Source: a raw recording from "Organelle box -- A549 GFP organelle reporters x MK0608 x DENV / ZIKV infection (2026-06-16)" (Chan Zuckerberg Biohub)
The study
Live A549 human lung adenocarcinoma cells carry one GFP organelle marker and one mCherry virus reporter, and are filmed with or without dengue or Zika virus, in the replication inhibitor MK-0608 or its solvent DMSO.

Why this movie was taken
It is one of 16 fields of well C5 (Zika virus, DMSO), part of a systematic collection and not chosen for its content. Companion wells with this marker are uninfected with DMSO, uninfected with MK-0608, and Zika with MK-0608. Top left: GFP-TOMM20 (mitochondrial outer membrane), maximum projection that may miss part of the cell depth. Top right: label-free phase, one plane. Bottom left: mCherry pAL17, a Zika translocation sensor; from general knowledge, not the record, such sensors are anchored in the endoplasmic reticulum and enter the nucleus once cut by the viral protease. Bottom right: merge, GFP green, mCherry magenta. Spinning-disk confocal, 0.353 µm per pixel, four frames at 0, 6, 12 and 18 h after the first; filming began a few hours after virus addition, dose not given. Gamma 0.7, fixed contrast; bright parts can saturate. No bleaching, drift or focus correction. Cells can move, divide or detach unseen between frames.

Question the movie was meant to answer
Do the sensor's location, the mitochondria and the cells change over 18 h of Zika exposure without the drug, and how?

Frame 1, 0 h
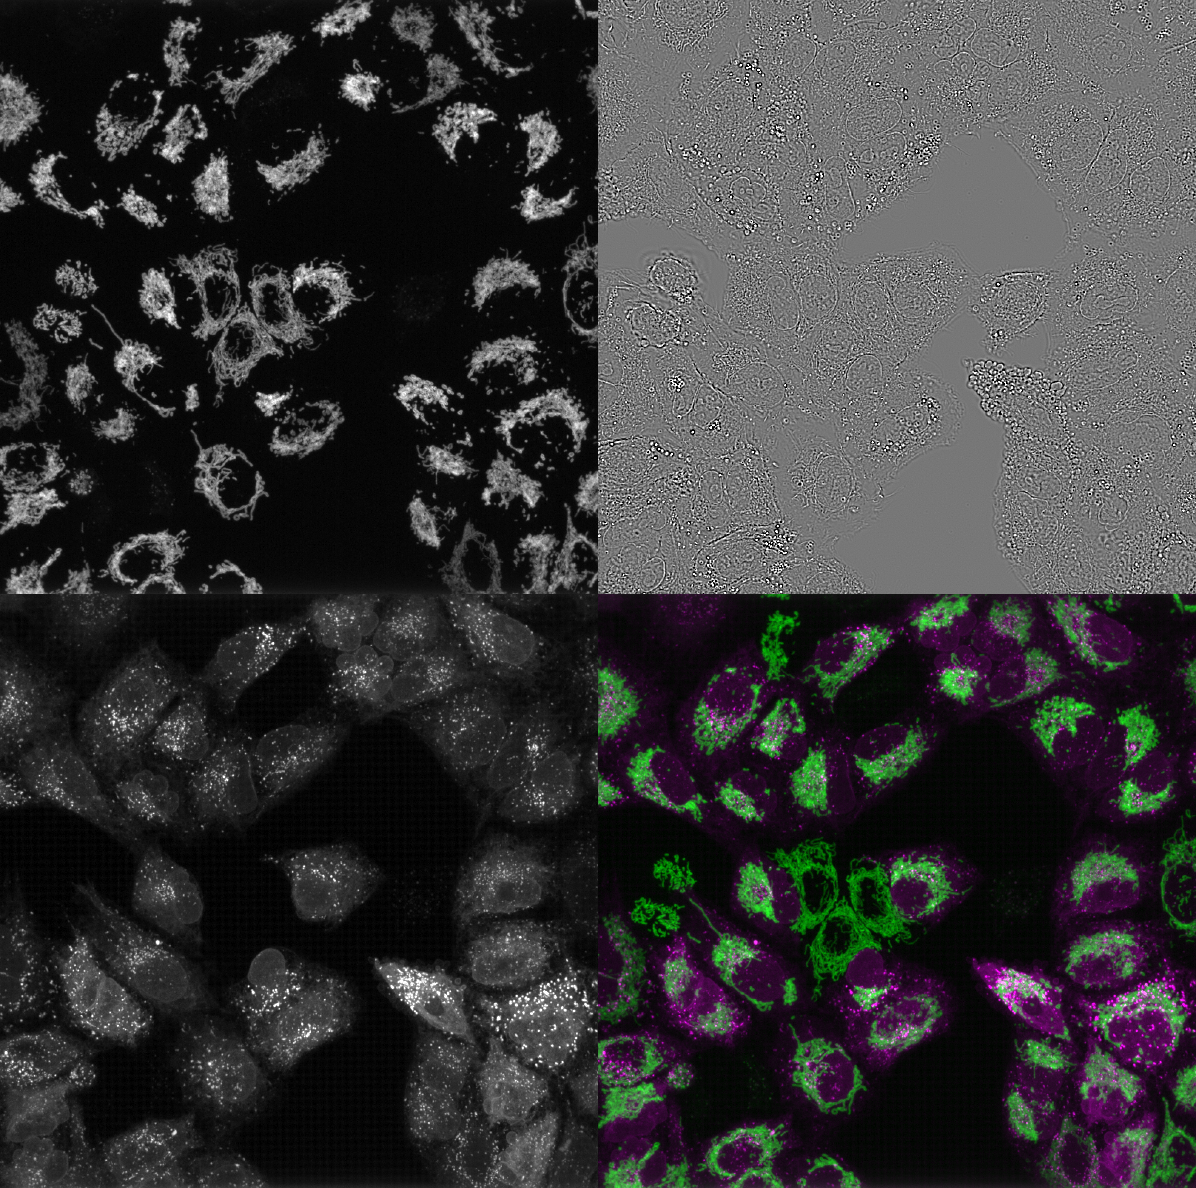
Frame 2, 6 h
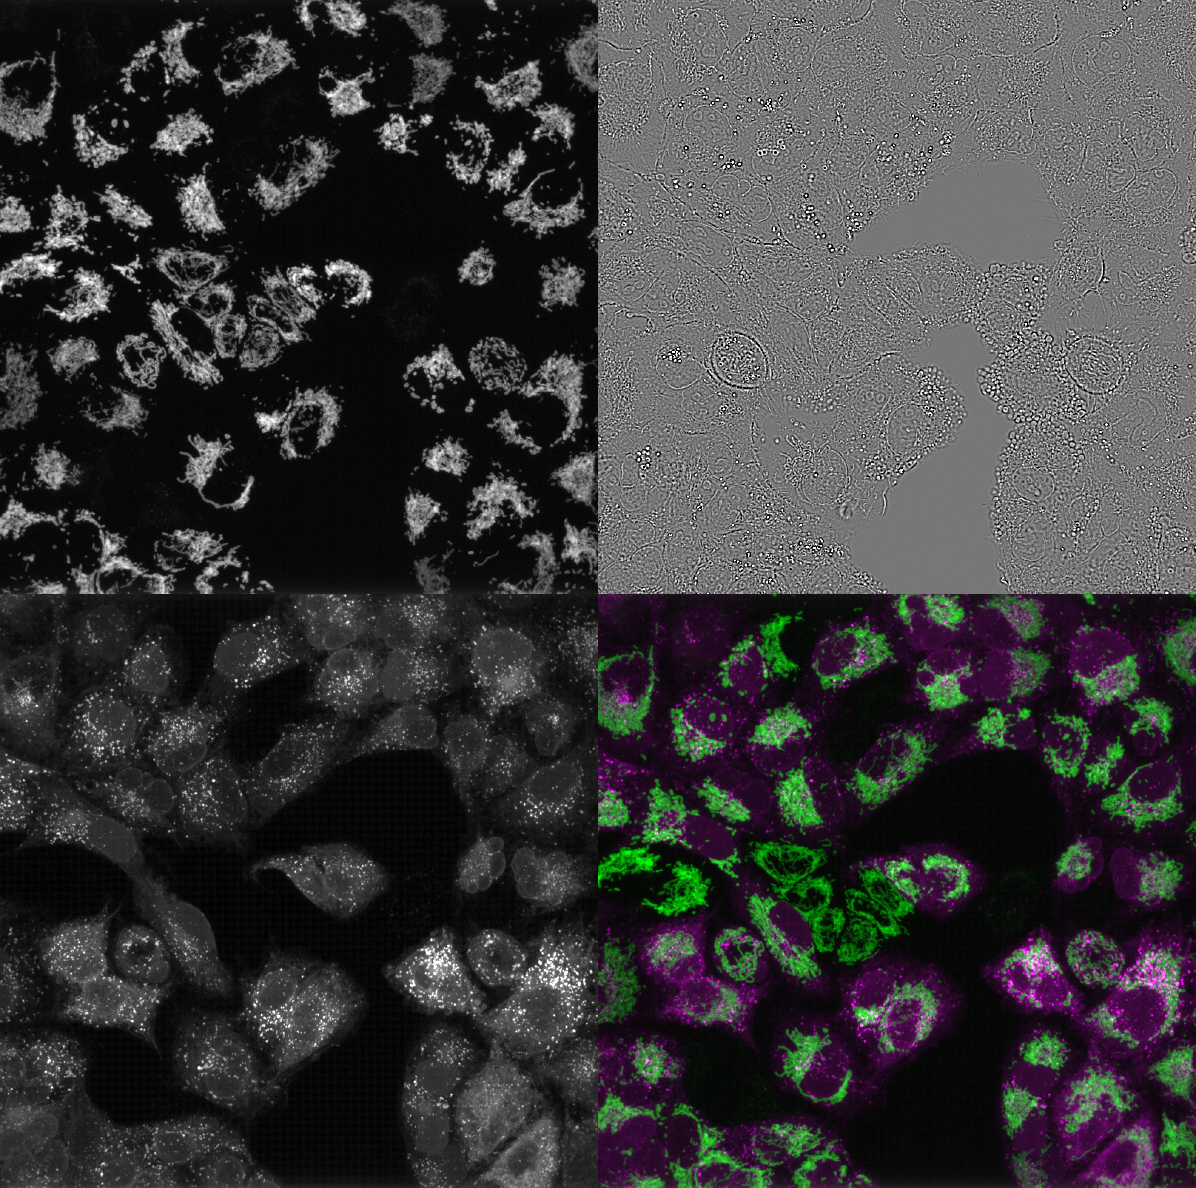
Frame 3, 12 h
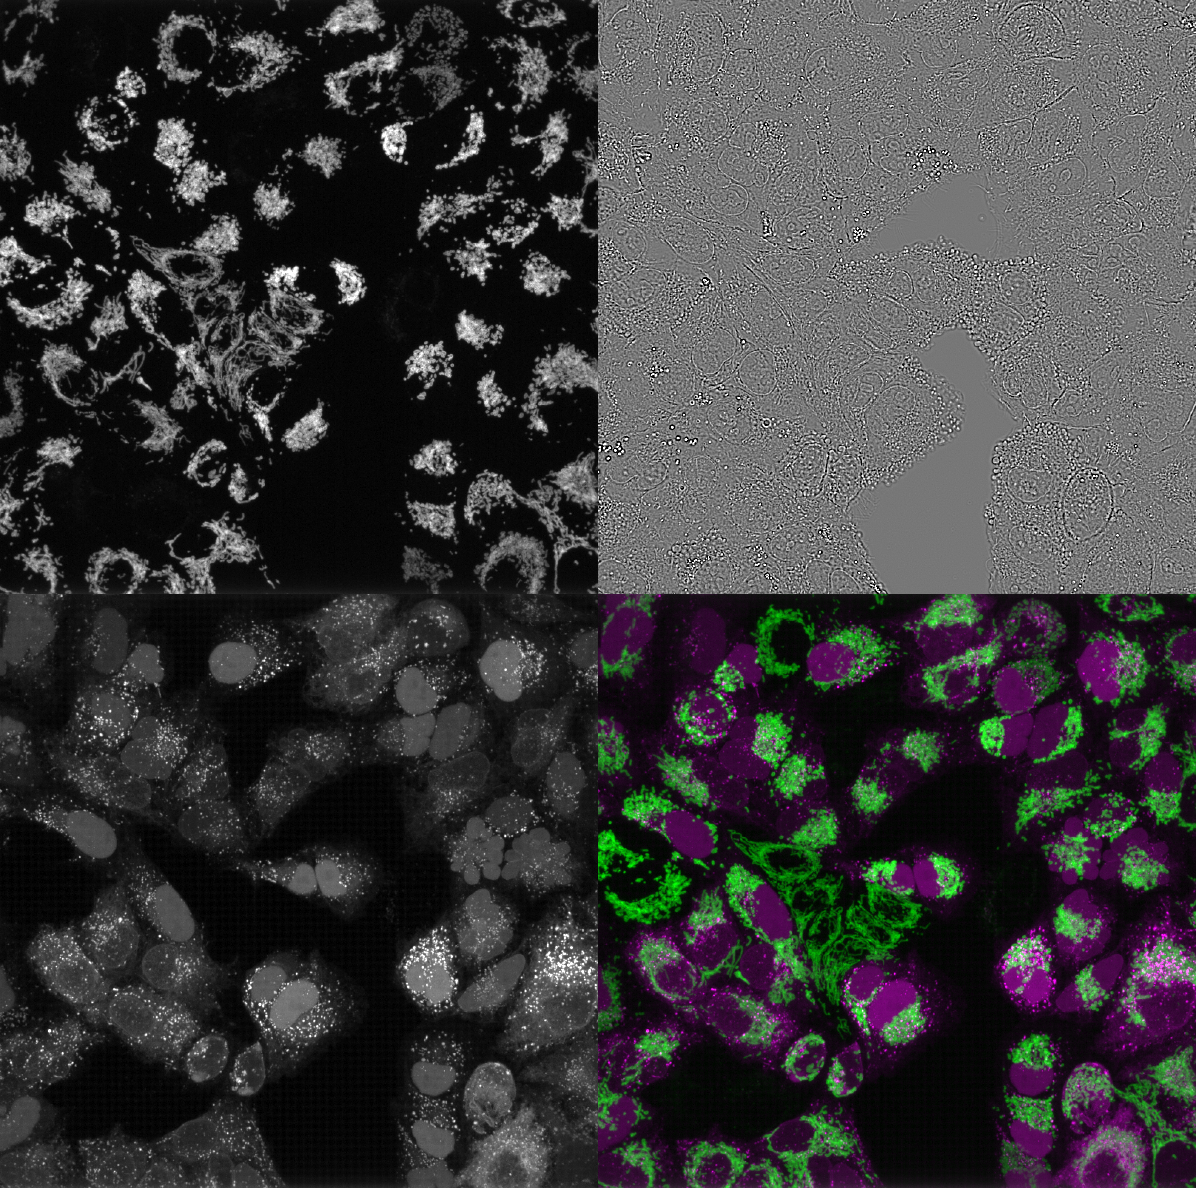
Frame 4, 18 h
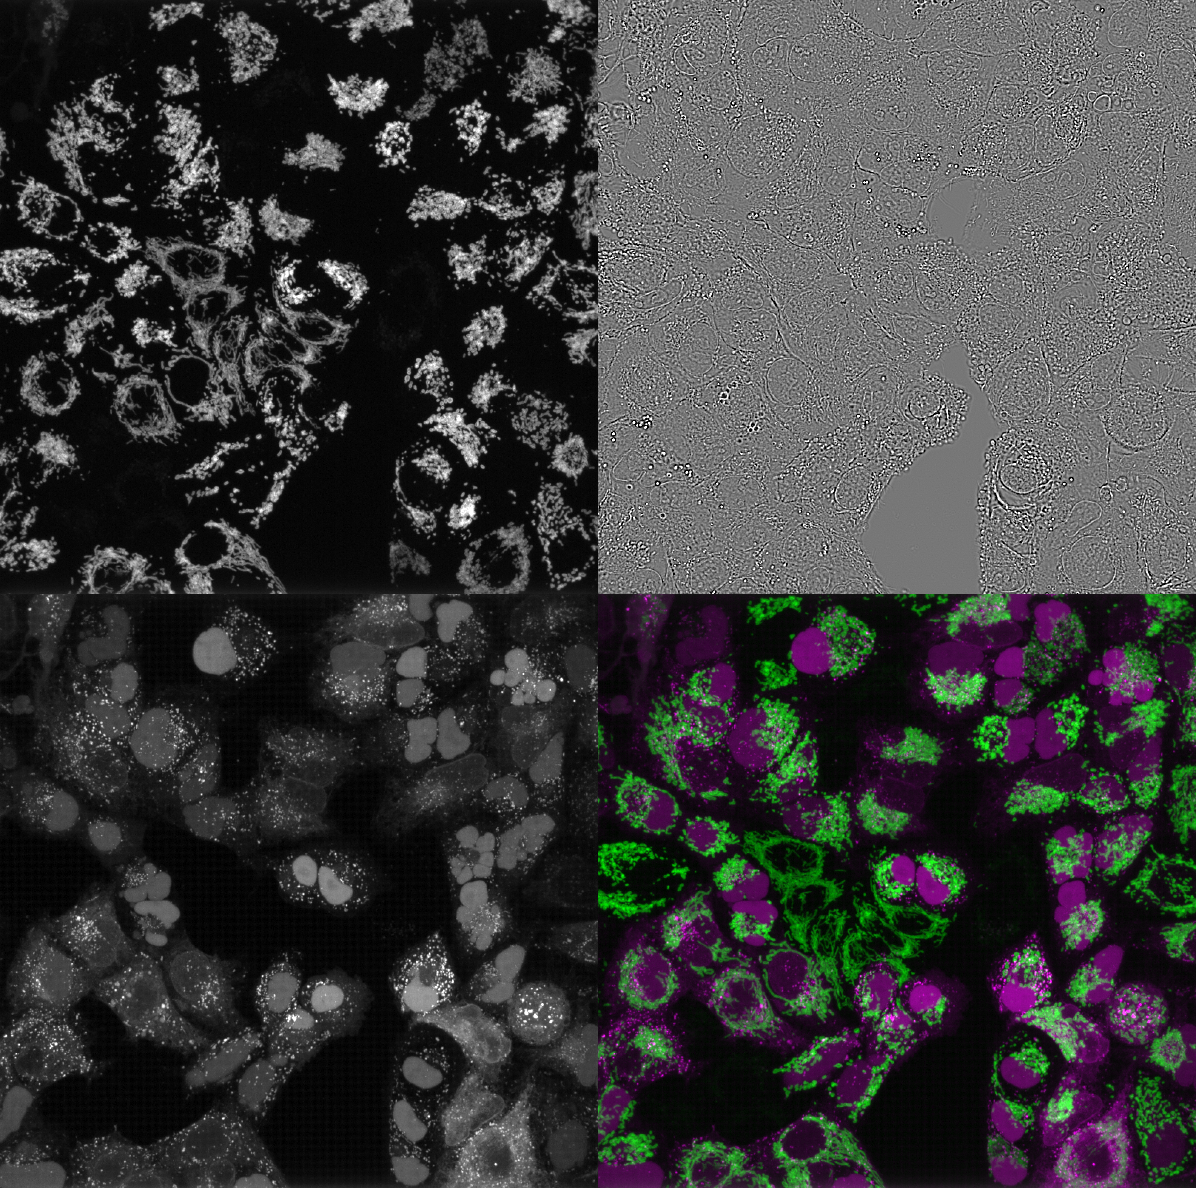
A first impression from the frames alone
The supposed daughter pair may be one cell with two nuclei or a split nucleus, its mitochondria parted to opposite poles. Frames show one mitochondrial ring at 0 h, two masses with a cleft at 6 h, two bright clumps on opposite sides at 12 h, and two touching sensor-filled nuclear bodies flanked by separate rounded mitochondria at 18 h. The sensor outline still looks like one spindle or diamond-shaped cell at 6, 12 and 18 h, with no clear border between the halves. The notes read this as two daughters. Inference: failed cytokinesis or nuclear cleavage in one cell fits as well. If so, nuclear splitting and mitochondrial polarisation began before detectable protease activity, and the clumps at 12 h loosened again without killing the cell.

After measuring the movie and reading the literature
Paired nuclei are probably two daughter cells
In a Zika-exposed culture, one pair of nuclei suspected of sharing a single cell has a partial dark partition between its halves and most likely belongs to two daughter cells lying side by side, but no membrane was imaged and one cell with two nuclei cannot be excluded.

Two things limit this verdict. No membrane or DNA channel is shown, and my best border test, a dark slit in the sensor, proved neither specific nor sensitive. What follows concerns one pair.

The question is whether two nuclei with mitochondria at opposite poles belong to one Zika-exposed cell whose nucleus split, or to two daughters. The sequence is mostly as described: one nucleus in a mitochondrial ring at 0 h, two masses at 6 h, compact opposite clumps at 12 h, looser masses at 18 h. Two sensor-filled nuclei are already obvious at 12 h.

The claim that no border separates the halves does not hold. At 6 h an oblique slit falls to about a third of the signal beside it and continues as a bright line between two nuclear territories. At 12 and 18 h gaps lie above and below the nuclei, interrupted only where these press together. I infer a cell boundary. But of 24 other slits found by the same rule in three fields, only about 15 lay at visible borders; the rest lay among puncta or were unclear.

A division filmed in another field of the same well is the stronger argument. Its telophase pair at 0 h has, at 6 h, abutting nuclei with mitochondria outward, and looks like one cell with no detectable slit, yet by 12 h it is plainly two cells. A one-cell outline at 6 h therefore does not show failed division. Mitochondria extending away from the division plane are published for late cytokinesis (PMC4538849). A possible uninfected comparison in B5_2 did not show this layout, and its daughters could not be identified.

Some measurements go the other way. This pair stays together through 18 h, while the filmed sisters part by 12 h. Its nuclear sensor levels stay closer (ratios 0.93 and 0.95) than in the filmed sisters (0.85, 0.69, 0.86) or the C5_4 pair, which diverges. Shared cytoplasm would explain both, so I raised failed cytokinesis to about 15%.

Lobing of one nucleus fits poorly. In the two clearest multi-lobed clusters, lobes surround puncta and mitochondria, the reverse of this pair; and the second nuclear territory appears before sensor enters nuclei. Bean-shaped nuclei are known in Zika infection, and the same paper saw normal cytokinesis in the few mitotic cells (PMC8699624).

Ordinary division is about 78% likely. That division failed or nuclei split because of Zika is untested, and division explains why the change preceded sensor activation. The projection could hide a thin border, but would not readily create the parallel changes in both channels. The finding is ordinary and scores low.

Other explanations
1. Failed or incomplete cytokinesis (one binucleate or bridged cell), about 15%. For: prolonged contact, compact outline, near-equal nuclear sensor. Against: slit and edge gaps.

2. Lobing or cleavage of one interphase nucleus, about 4%. For: lobed sensor-filled nuclei are frequent in this well at 12-18 h. Against: in the two clearest multi-lobed clusters inspected (2 of 2) lobes surround puncta and mitochondria, whereas here nuclei abut centrally and mitochondria lie outside; and the second territory precedes nuclear filling.

3. A second cell moved in unseen, about 3%. Nothing needs it, but 6 h gaps allow it.

4. Image artefact. Projection could hide a thin border or let overlapping cells look joined, and display gamma and saturation exaggerate the 12 h clumps. It would not readily create two nuclei, a GFP split and edge gaps in several frames. No convincing tile seam was found.

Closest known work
Nearest: PMC4538849 (opened at passages). Wild-type cells in late cytokinesis extend mitochondria outward from the division plane. Same: two masses on outer poles. Differs: no virus, no sensor, not followed for 18 h. What is left as new: nothing beyond one example in a Zika-exposed A549 culture.

PMC8699624 (opened at passages): in Zika-infected SNB19 cells the few mitoses seen had normal spindles and cytokinesis; the mature viroplasm makes nuclei bean-shaped. Differs: other cell line, ER imaging, no pair tracked.

PMC5303270 (opened at passages): extra centriolar foci and misplaced spindles in Zika infection, polyploid cells excluded; bears on rival 1 only.

PMC7381349 (opened at passages): fragmented mitochondria in Zika-infected RPE cells.

PMC5180086 (abstract only): mitotic abnormalities in Zika-infected neural progenitors. Searches for Zika binucleation or septin cleavage found no direct match.

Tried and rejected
Automatic nuclear segmentation across conditions: outlined cytoplasm where nuclei were unfilled, so no binucleation or lobing rate is claimed. Separate 12 h nuclear areas: nuclei merged at every threshold. Nuclear equality as a test of shared cytoplasm: leans toward one cell but not decisive. One C5_12 12 h value in a check (0.038) came from a misplaced point; re-measured as 0.177. Slit detector as a border test: failed as a stand-alone test. B5_2 as an uninfected control for apposed sisters: withdrawn from my first draft, daughter identity unclear. Phase: an arc between the halves may be a nuclear edge.

